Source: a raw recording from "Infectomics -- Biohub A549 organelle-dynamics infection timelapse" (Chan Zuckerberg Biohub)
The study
Live A549 human lung adenocarcinoma cells carrying fluorescent reporters are filmed over time on Mantis, a combined label-free and light-sheet microscope, under three conditions: uninfected, dengue virus (MOI 5) and Zika virus (MOI 5), with 81 fields each. The collection pairs label-free and fluorescence images of organelle dynamics during infection.

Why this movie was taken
It is one of many fields from the uninfected control well B2, with no virus or vehicle added, and was not chosen for what it shows. Left panel: fluorescence, green = CAAX-mScarlet (plasma membrane), magenta = H2B-IFP (nucleus). Right panel: label-free phase of the same field, one plane. There are 11 frames, 120 min apart, from 5 h to 25 h after the other wells were infected (taking the archive's 'hours post perturbation' as the first frame); 0.260 µm per pixel. Fluorescence is a projection that may not span the cells' whole depth, shown with gamma 0.7 and fixed contrast; the brightest parts can saturate. Bleaching, drift and focus are uncorrected. Fields of one well can overlap, so they are not independent replicates.

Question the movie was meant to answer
How do the shape, position, number and membrane and nuclear appearance of uninfected cells behave over these 20 h, as a baseline for the infected wells?

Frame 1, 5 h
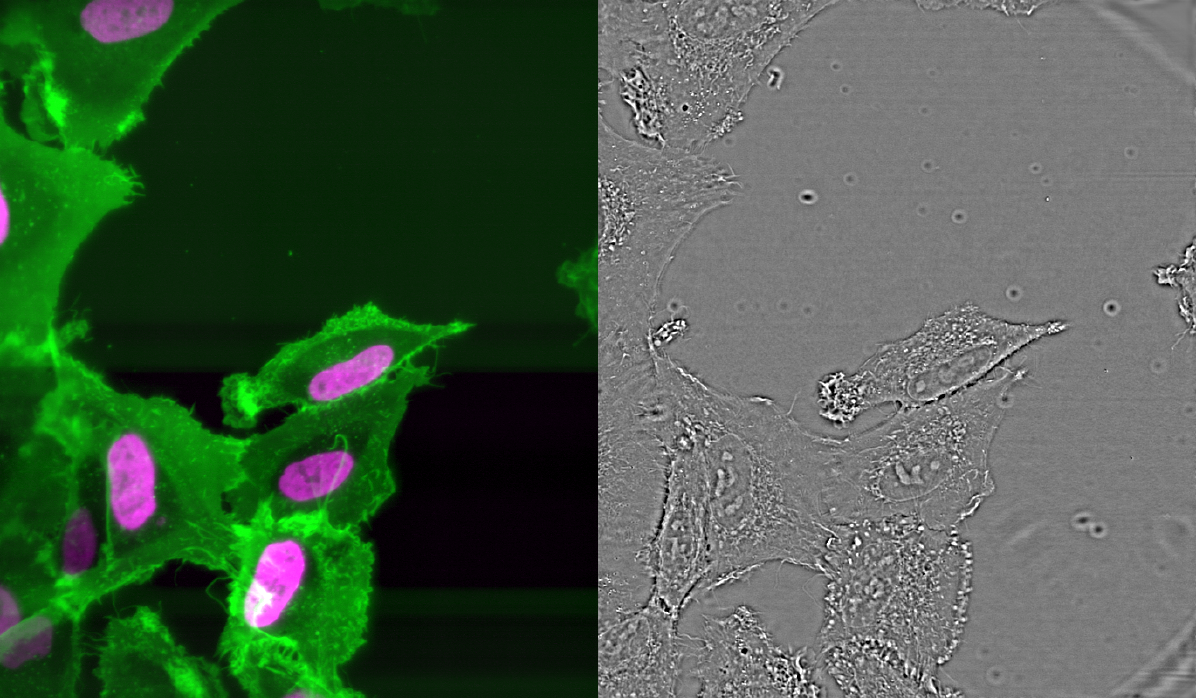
These uninfected A549 cells form a loose, subconfluent sheet bordering bare substrate, and they look healthy, adherent and in interphase. A549 is a lung adenocarcinoma line of alveolar epithelial type; its cells are known to crawl, ruffle, form weak, changeable contacts and divide about once a day. CAAX-mScarlet carries a lipid anchor that holds it on the inner face of the plasma membrane, so it reports edges, folds and protrusions, while H2B-IFP sits in chromatin and reports nuclear shape and mitosis.

The nuclei are smooth ovals with mottled chromatin and dark gaps, which match the nucleoli in phase where both are clear; none shows condensed chromosomes or fragmentation. Cells along the free edge are broadly spread, with ruffles and fine filopodia or retraction fibres. The uppermost cell of the central group is polarised, with a ruffled knob at one end and a thin point at the other, though one frame cannot say which end leads. Reporter levels differ between cells, probably through expression; the whitest nucleus likely has membrane folds projected over it.

The next 20 h will show how much movement, reshaping, division and death occur without virus, the baseline against which dengue or Zika effects must be judged.

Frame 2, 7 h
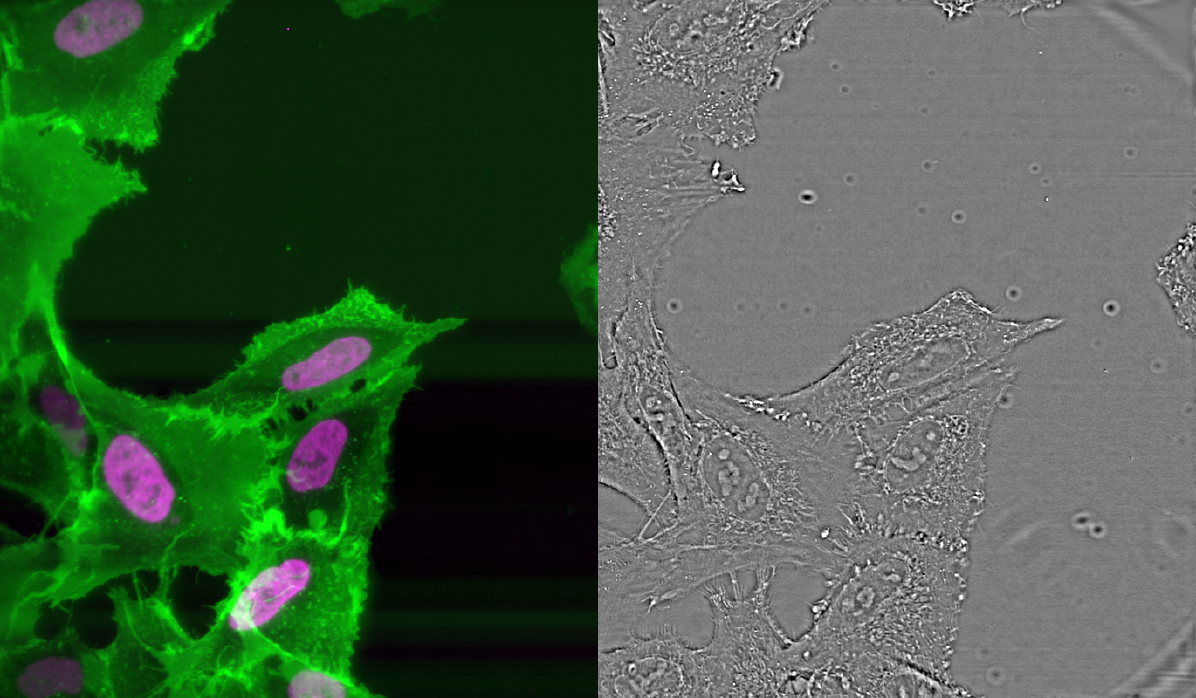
The sheet is remodelling by crawling and new contact formation, with no mitosis or death in view. The uppermost cell has spread its ruffled end onto the neighbouring large cell, filling most of the gap, while its thin point has hardly moved and its nucleus has shifted about 6.5 µm toward the contact. The ruffled end therefore led, probably by actin-driven lamellipodial extension, with the point as an anchored tail. Small gaps crossed by membrane strands remain along its lower border, so the junction looks incomplete.

Below, a neighbour now reaches the group through thin processes, either advancing protrusions or retraction fibres. Nuclei have turned, most clearly in the cell beneath the uppermost one, probably as the cell bodies reshaped. The dim nucleus on the left lies about 30 µm farther up, if it is the same one. H2B signal has fallen by roughly 15–30% in the measured central nuclei without any change in chromatin pattern, so bleaching or illumination is likelier than biology.

A small, faint H2B body beside the large cell's nucleus was already present at 5 h, so a micronucleus is possible and the first note overlooked it.

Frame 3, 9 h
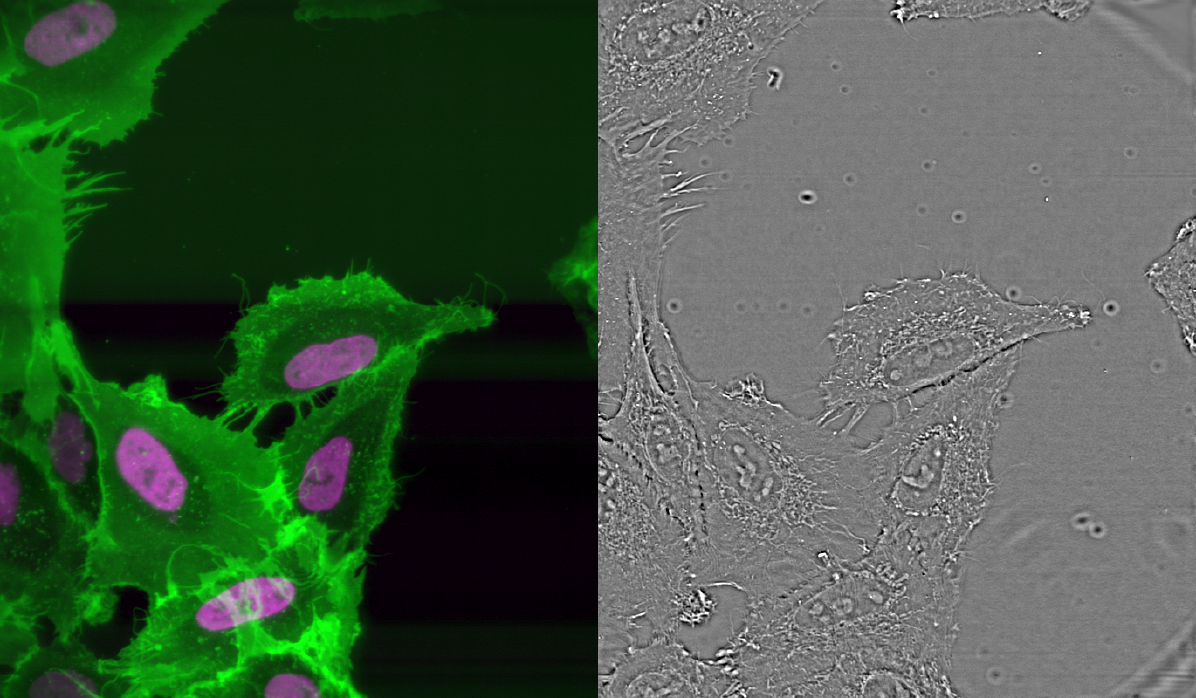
The contact made by 7 h did not last: the uppermost cell has pulled back from the large cell, opening a gap spanned only by thin strands, probably retraction fibres that still hold where adhesions resist. Its nucleus has barely moved, so mainly the cell margin withdrew. Its opposite point has meanwhile advanced about 7 µm and become blunt, with fine filopodia, so calling it an anchored tail no longer fits; polarity may be reversing, probably through a shift in Rac-driven actin assembly.

Two neighbours at the upper left are also withdrawing, by different amounts. The lower one has pulled in its pointed lamella by 11–16 µm, leaving straight retraction fibres on the substrate, while the upper one's margin has receded by roughly 4–7 µm together with its nucleus. The large cell has a new ruffle on its free edge, while the cell below has turned its nucleus and closed much of the gap between them.

The small H2B body has kept its place beside the large cell's nucleus, strengthening the micronucleus reading. No mitosis or death is visible.

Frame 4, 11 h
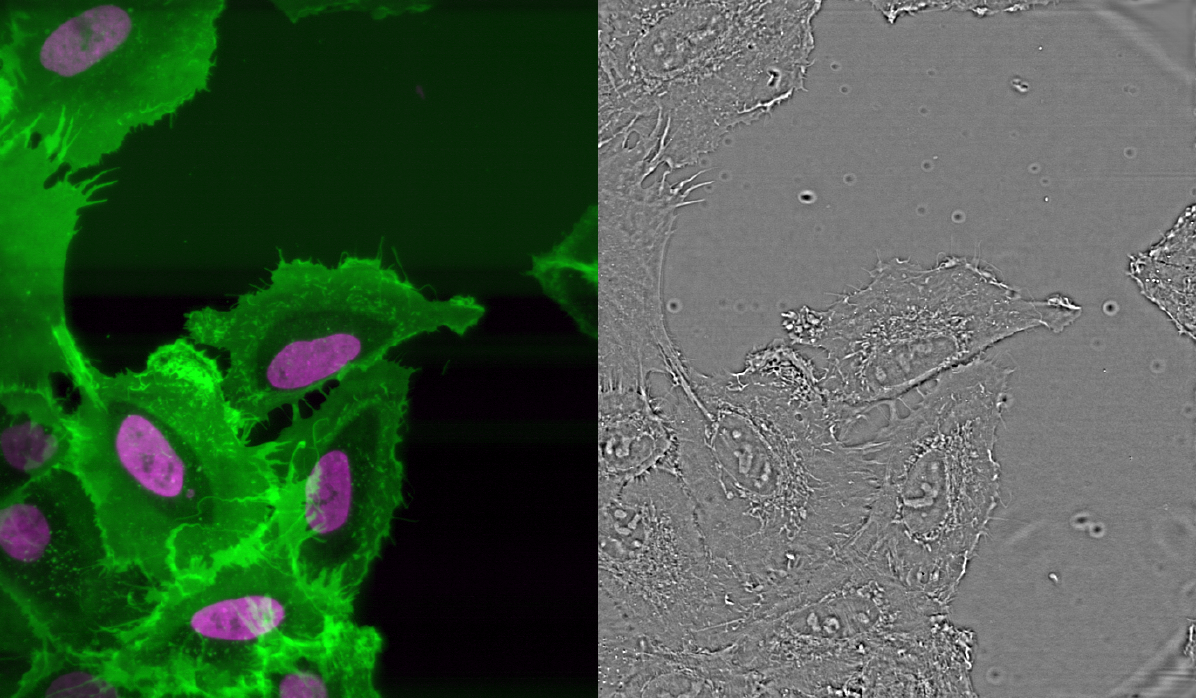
Several cells have swung back from withdrawal to protrusion, so their edges are cycling rather than migrating steadily. The upper of the two upper-left cells has pushed its lamella roughly 8–13 µm out over bare substrate, with its nucleus following by about 4 µm. Its lower neighbour, which left the retraction fibres, has regained only about 5 µm, so neighbours are not cycling in step. The uppermost cell of the central group has put out a new ruffled lobe at its original ruffled end, its nucleus has moved about 5 µm the same way, and its opposite tip has drawn back slightly, so the polarity reversal I suggested at 9 h did not hold.

The large cell's small ruffle has grown into a broad, folded one near that lobe, probably driven by branched actin. A gap along its lower margin has closed, while the dim-nucleus cell on its left, if correctly matched, has rounded its nucleus and moved away, opening a small gap. Membrane folds now cross one side of the nucleus in the cell beneath the uppermost one, probably from a neighbour's overlapping lamella.

The micronucleus candidate still accompanies its nucleus; no mitosis or death is visible.

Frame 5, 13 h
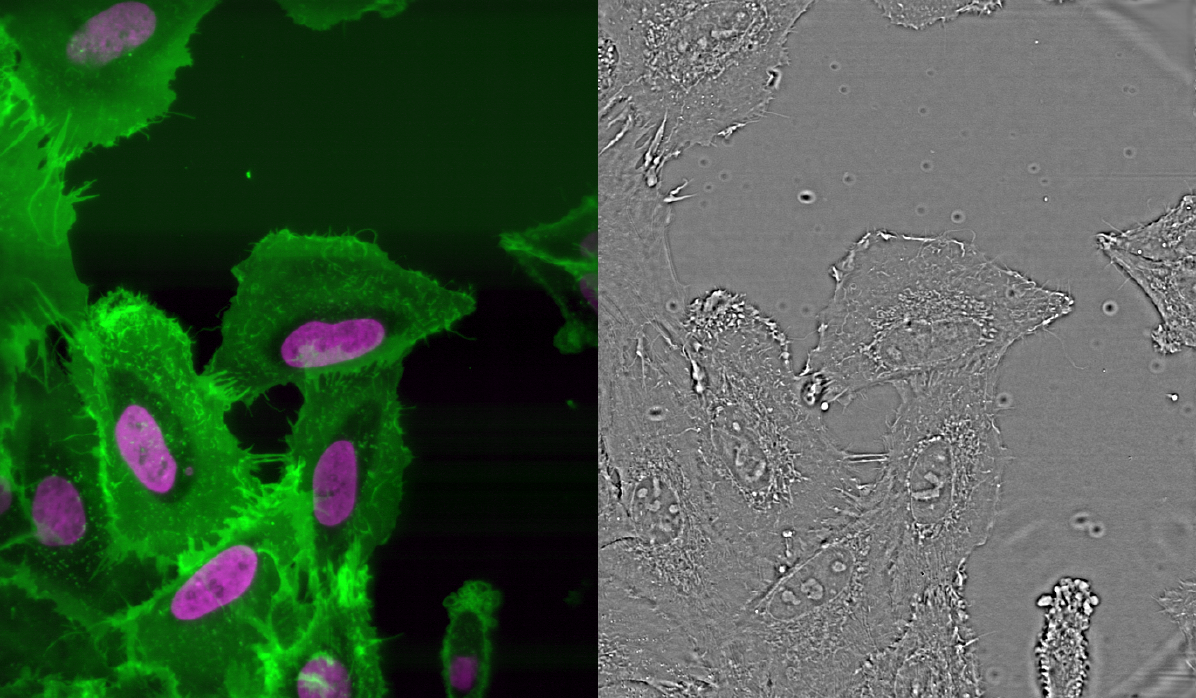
The large cell has become the clearly polarised one: its ruffle has grown into a broad, rounded front that has advanced about 14 µm past its neighbours into open space, while its nucleus has moved only about 2 µm. Branched-actin protrusion is probably running ahead of cell-body traction.

The uppermost cell has lost its ruffled lobe, and its nucleus has shifted about 7 µm, away from that end and toward the free edge, so its protrusion at 11 h was also short-lived. It has closed the strand-crossed slit with the cell beneath, and membrane now lies over its nuclear edge, suggesting overlap. The large cell has meanwhile pulled apart from that lower neighbour, leaving a gap still spanned by taut strands.

Across the bare substrate from the uppermost cell's tip, two nuclei now show at the margin of the view, so two cells are advancing into it there. A narrow cell with a knobbly, ruffled or blebbing end has entered from below; crawling is likely, but its compact, partly cropped body leaves stress possible. The micronucleus candidate persists, and I see no mitotic figure. Nuclear matches on the left are now uncertain.

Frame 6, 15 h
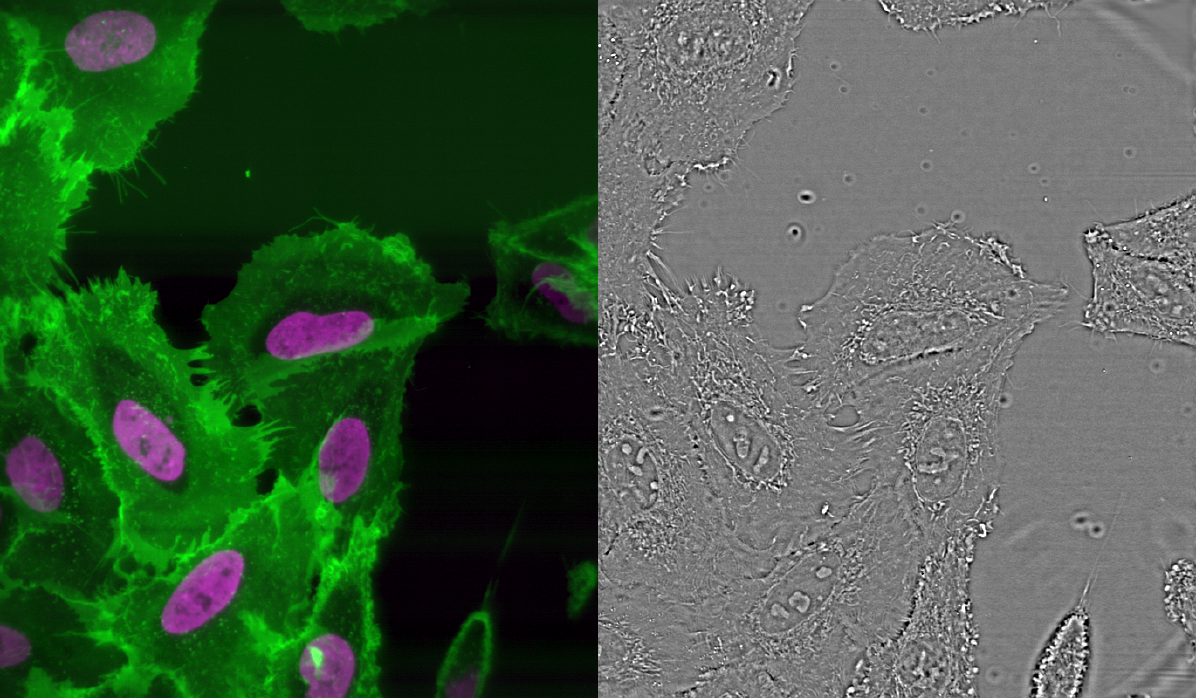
The central cells have closed ranks, filling most of the gap that had opened by 13 h. The large cell has redirected its protrusion: its rounded ruffle has flattened into a spiky edge that has gained little ground, while its flank has spread roughly 10 µm and laid a finger-edged sheet over the lower neighbour. That neighbour's nucleus has moved about 6.5 µm toward the uppermost cell, with broad membrane overlap between them. Small holes show the seal is incomplete; overlap rather than a smooth junction fits weak A549 contacts.

The narrow cell has lost its knobbly end and now tapers into a thin process, its nucleus having moved mostly out of view. Loss of the knobs argues against progressive dying, but whether the process is a retraction fibre or a new extension is unclear.

A neighbouring cell's broadened edge now nearly meets the uppermost cell's tip; its nucleus is pinched into two lobes under overlapping membrane, probably by squeezing. The micronucleus candidate has travelled about 13 µm, from the lower tip of its nucleus to the upper flank, while the nucleus moved only about 3 µm, so it is probably mobile in the cytoplasm. No mitosis or death is visible.

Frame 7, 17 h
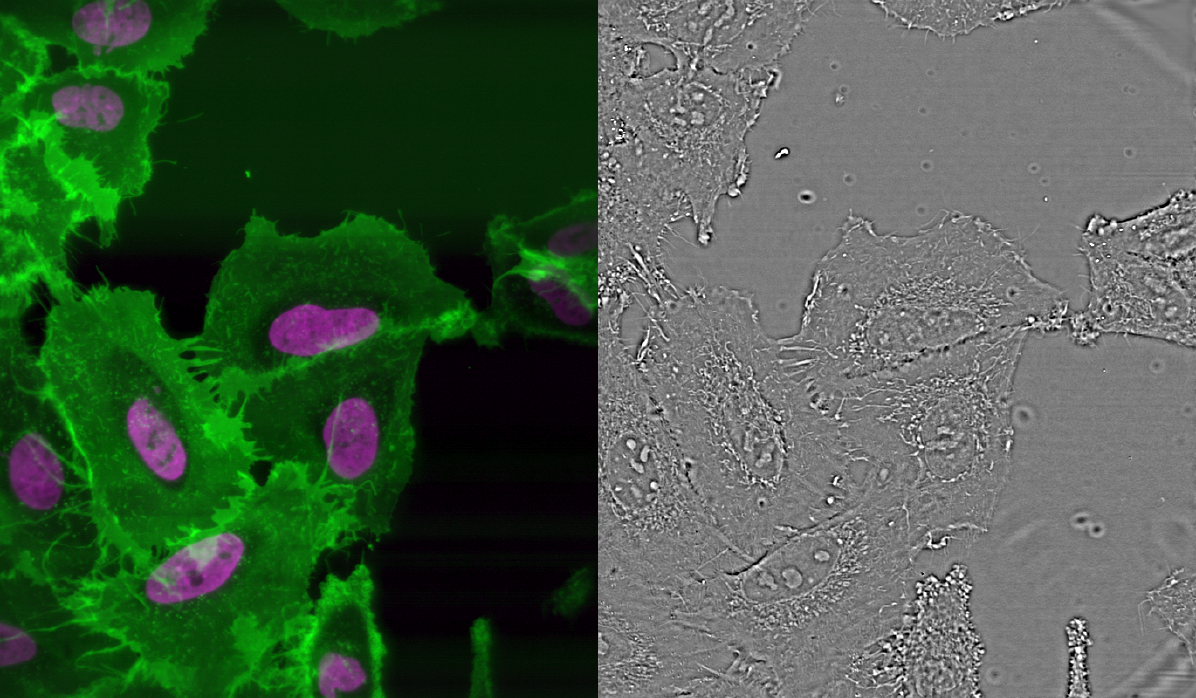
The upper-left part of the sheet has very probably produced this movie's first division. Where one broad cell held one nucleus at 15 h, two smaller spread cells now lie with their nuclei about 23 µm apart, on either side of the old position. Each nucleus has about two thirds of the earlier one's area and a little over half of its total H2B signal, as an even split of the chromatin predicts, whereas a neighbour crawling in need not match. Short H2B spurs also stick out from the facing sides of both nuclei, perhaps remnants of a stretched chromatin link. Mitosis and respreading could fit within 2 h, but no mitotic figure was caught.

The uppermost cell's tip now appears to touch its neighbour across the gap through a thin, knobbly bridge. The second nucleus there entered from outside the view, since two were already at that margin by 13 h.

The large cell's spiky front has smoothed into a flat lamella, with its micronucleus candidate now beyond the upper nuclear tip. The cell beneath the uppermost one has spread a few micrometres outward, while the cell at the lower margin has narrowed and pulled away. The narrow cell's thin process is gone, so it was probably a trailing fibre.

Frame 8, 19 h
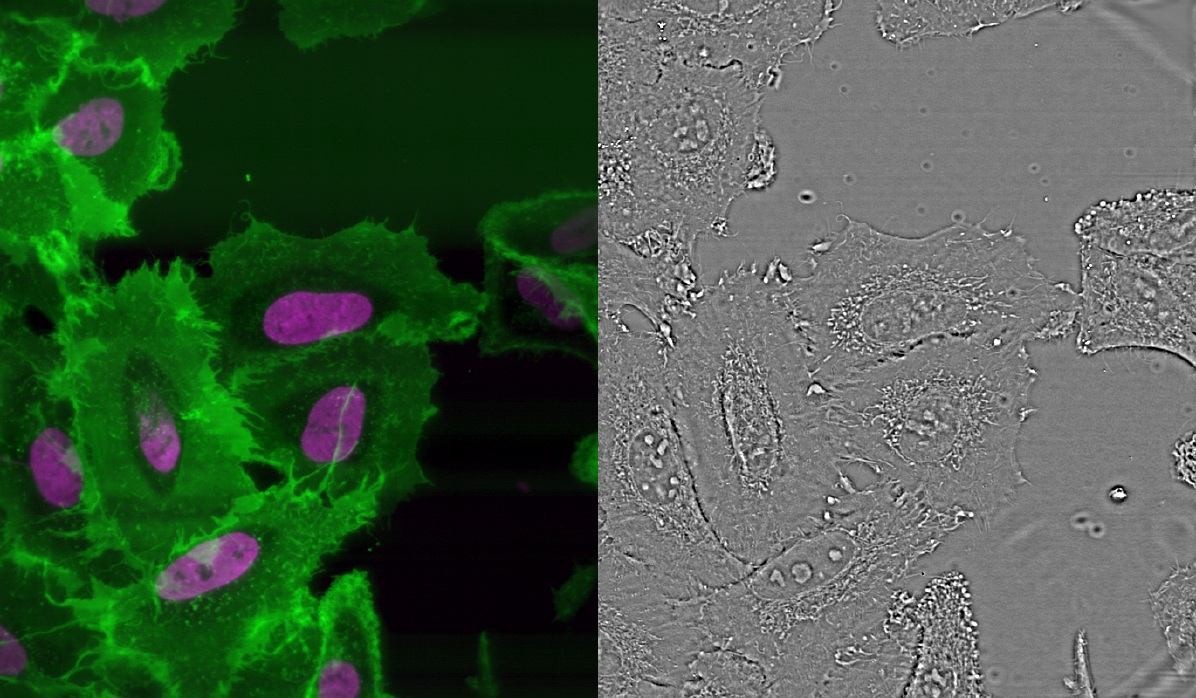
The large cell has switched from one protruding front to spreading on several sides: its upper margin carries fine fingers and a sheet has advanced toward the uppermost cell, whose own flank has spread to meet it, replacing most of the strand-crossed gap. Branched actin probably drives this.

Its nucleus is slimmer, and H2B fades along the upper half although phase still shows a long, intact-looking nuclear region. Its projected H2B total is only about half that at 17 h, and a tilt out of the projected depth fits better than chromatin loss; it also hides whether the micronucleus candidate persists.

In the upper left, the two probable daughters have moved apart to more than 30 µm, the lower one raising a new curled ruffle, which fits post-mitotic spreading. The nucleus left of the large cell trails a thin H2B strand that runs out of view. The strand was already there at 15 and 17 h, so it is lasting; a chromatin bridge to an unseen sister is the likeliest reading, a drawn-out nuclear tail the alternative.

A small phase-dense particle with faint H2B-channel signal on bare substrate may be a dead-cell fragment or debris. No visible cell is clearly dying or in mitosis.

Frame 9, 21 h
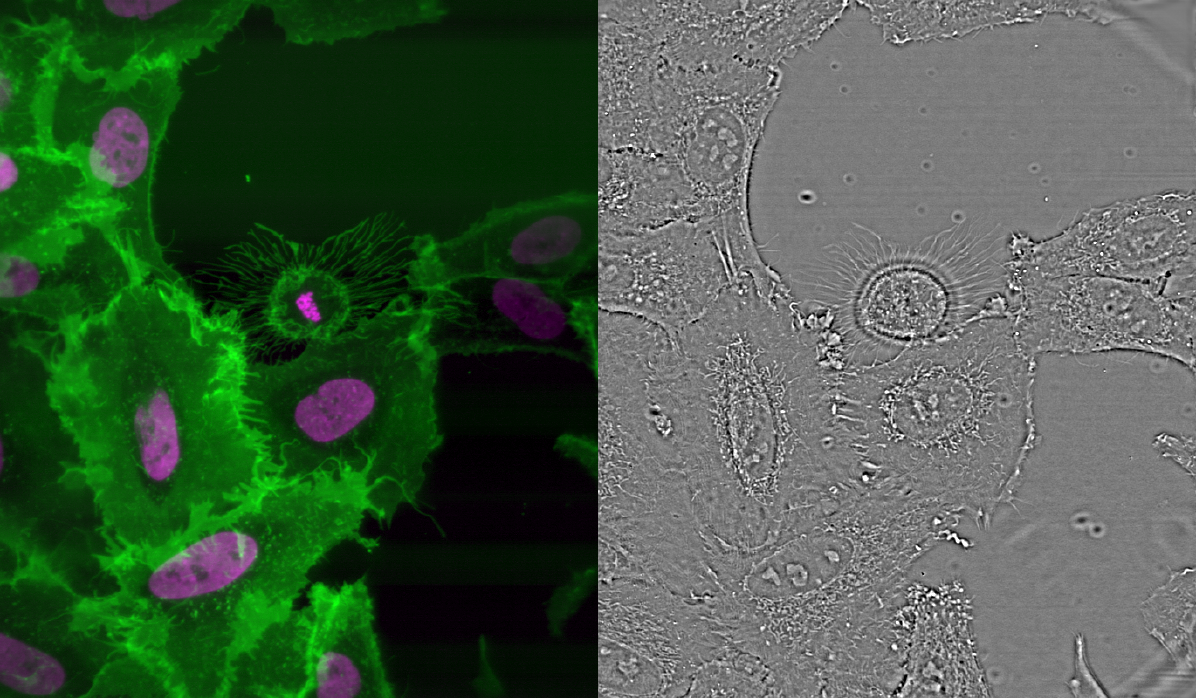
The uppermost cell has entered mitosis, the first division stage caught directly here. Its interphase nucleus, about 29 µm long at 19 h, has become a compact, ragged H2B plate about 7–8 µm long, so it is in late prometaphase or metaphase. The plate holds only about a fifth of the former H2B signal, so the projection probably catches just part of the chromosomes in the now tall cell. The body has rounded to about 20 µm, and CAAX-mScarlet lines dozens of retraction fibres fanning over its former footprint. In other cells, focal-adhesion disassembly (PMC9106588), cortical actomyosin tension and hydrostatic pressure (PMC4696517) drive rounding, while such fibres keep the cell anchored and can guide the spindle and respreading (PMC7614879).

Neighbours stay spread. The cell beneath has turned its nucleus and lost the membrane fold across it, and the upper-left cell has replaced its curled ruffle with a smooth, concave edge, probably under tension, reaching toward the large cell. More H2B has reappeared in the large cell's nucleus, supporting tilt over chromatin loss, but its micronucleus candidate is not distinguishable.

The nucleus with the possible chromatin bridge has left its place, and at most its edge remains at the margin of the view, so that reading cannot be tested. The particle on bare substrate is gone, fitting loose debris.

